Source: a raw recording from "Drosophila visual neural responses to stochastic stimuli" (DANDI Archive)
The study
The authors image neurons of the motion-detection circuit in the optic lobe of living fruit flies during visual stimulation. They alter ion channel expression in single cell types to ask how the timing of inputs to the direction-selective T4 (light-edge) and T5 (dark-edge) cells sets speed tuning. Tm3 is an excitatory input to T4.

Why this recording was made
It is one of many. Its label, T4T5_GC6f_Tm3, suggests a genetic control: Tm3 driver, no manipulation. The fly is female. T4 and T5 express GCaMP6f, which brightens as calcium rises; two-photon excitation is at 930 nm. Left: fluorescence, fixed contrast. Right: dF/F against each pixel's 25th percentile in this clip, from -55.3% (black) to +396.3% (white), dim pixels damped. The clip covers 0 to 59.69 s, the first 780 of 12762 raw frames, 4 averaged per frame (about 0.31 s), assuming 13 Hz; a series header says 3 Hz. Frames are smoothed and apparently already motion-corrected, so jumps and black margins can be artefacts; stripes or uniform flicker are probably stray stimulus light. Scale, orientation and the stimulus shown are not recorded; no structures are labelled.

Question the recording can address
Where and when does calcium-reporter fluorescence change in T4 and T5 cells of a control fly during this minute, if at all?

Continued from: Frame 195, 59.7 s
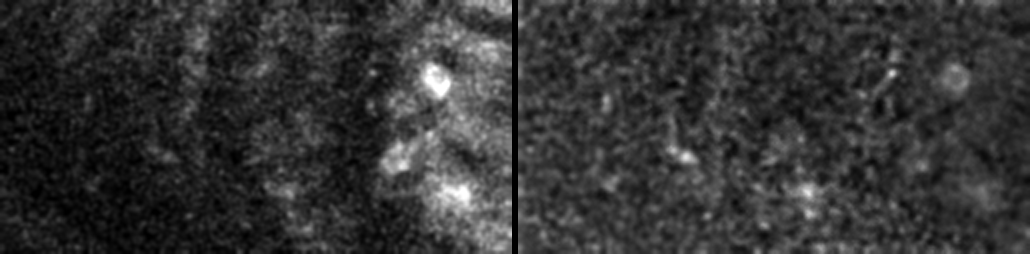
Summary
T4 and T5 cells compare the timing of inputs from neighbouring points in visual space, then send direction-selective signals to the lobula plate. Here GCaMP6f labels three curved bands, probably layered axon terminals, and a lumpy mass, probably cell bodies. In this presumed control fly, the terminals answer changes in light. An even background over unlabelled tissue, probably stray display light, rises at about 7-12.5, 31.5-36.5 and from 55.7 s, and falls at about 21-26 and 45-50 s. Each rise is followed within about 0.3 s by calcium in the outer and near bands (7.7-9.2, 32.0-33.2, 56.0-57.8 s). During later brightening and during dimming, calcium sweeps along the middle band: inward from its far end at 23.1-24.0 s and probably at 10.8-11.4 and 59.1-59.7 s, outward at 33.5-35.7 and 45.8-47.7 s. Mid-band sites stay on for about two seconds after the dimming sweeps. The bands are mostly quiet on the bright plateaus (15-21 and 38-45 s), and one near-band site flickers in the dark. Bodies in the mass brighten later than the terminals and fade over several seconds.

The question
The movie answers this largely. Calcium-reporter fluorescence does change: fast, local rises occur in the bands and slower ones in compact bodies of the mass. The band pattern repeats at about 24 s, more closely than chance, and the three other controls checked show the same background light, so a recurring stimulus probably drives it. Brightening would favour T4 and dimming T5, but the reporter does not separate them. Some changes are not calcium: the rim at 33.5 s is displaced tissue, and the dF/F streaks at 15-20 and 39-45 s are even added light in dim gaps. The clip cannot identify layers, and the exact stimulus is inferred only from stray light. Without a manipulated fly, it cannot test speed tuning, and the uncertain frame rate makes all durations provisional.

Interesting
1. Middle-band activity reverses direction between cycles: inward while light falls at 23.1-24.0 s, outward while it falls at 45.8-47.7 s. A dark edge crossing a retinotopic map in opposite directions would do this. Yet if one layer prefers one direction, it should not respond strongly to both. The band may mix layers, or the edges may share a component of motion. Confidence is high for the order, low for the cause. Aligning stimulus records to each band, or presenting edges at several angles, would test it.

2. Bodies in the mass brighten at the same places after the first and third brightening (8.5-10 and 57-59 s), with a different pattern after the second. If these are somata, different cells may report different edge directions through slow calcium. Confidence is moderate: texture between them is preserved, but stimulus-evoked brain movement could also repeat, and this recurrence was not found in the mass of the other controls checked. A calcium-insensitive red label would decide it.

3. Two middle-band sites stay active for about two seconds after each dimming sweep (24.0-25.8 and 48.6-50 s) but not after the brightening sweeps. T5 terminals might hold calcium longer than T4 terminals, or a second edge might follow. Confidence is low. Labelling T4 and T5 separately with the same edges would test it.

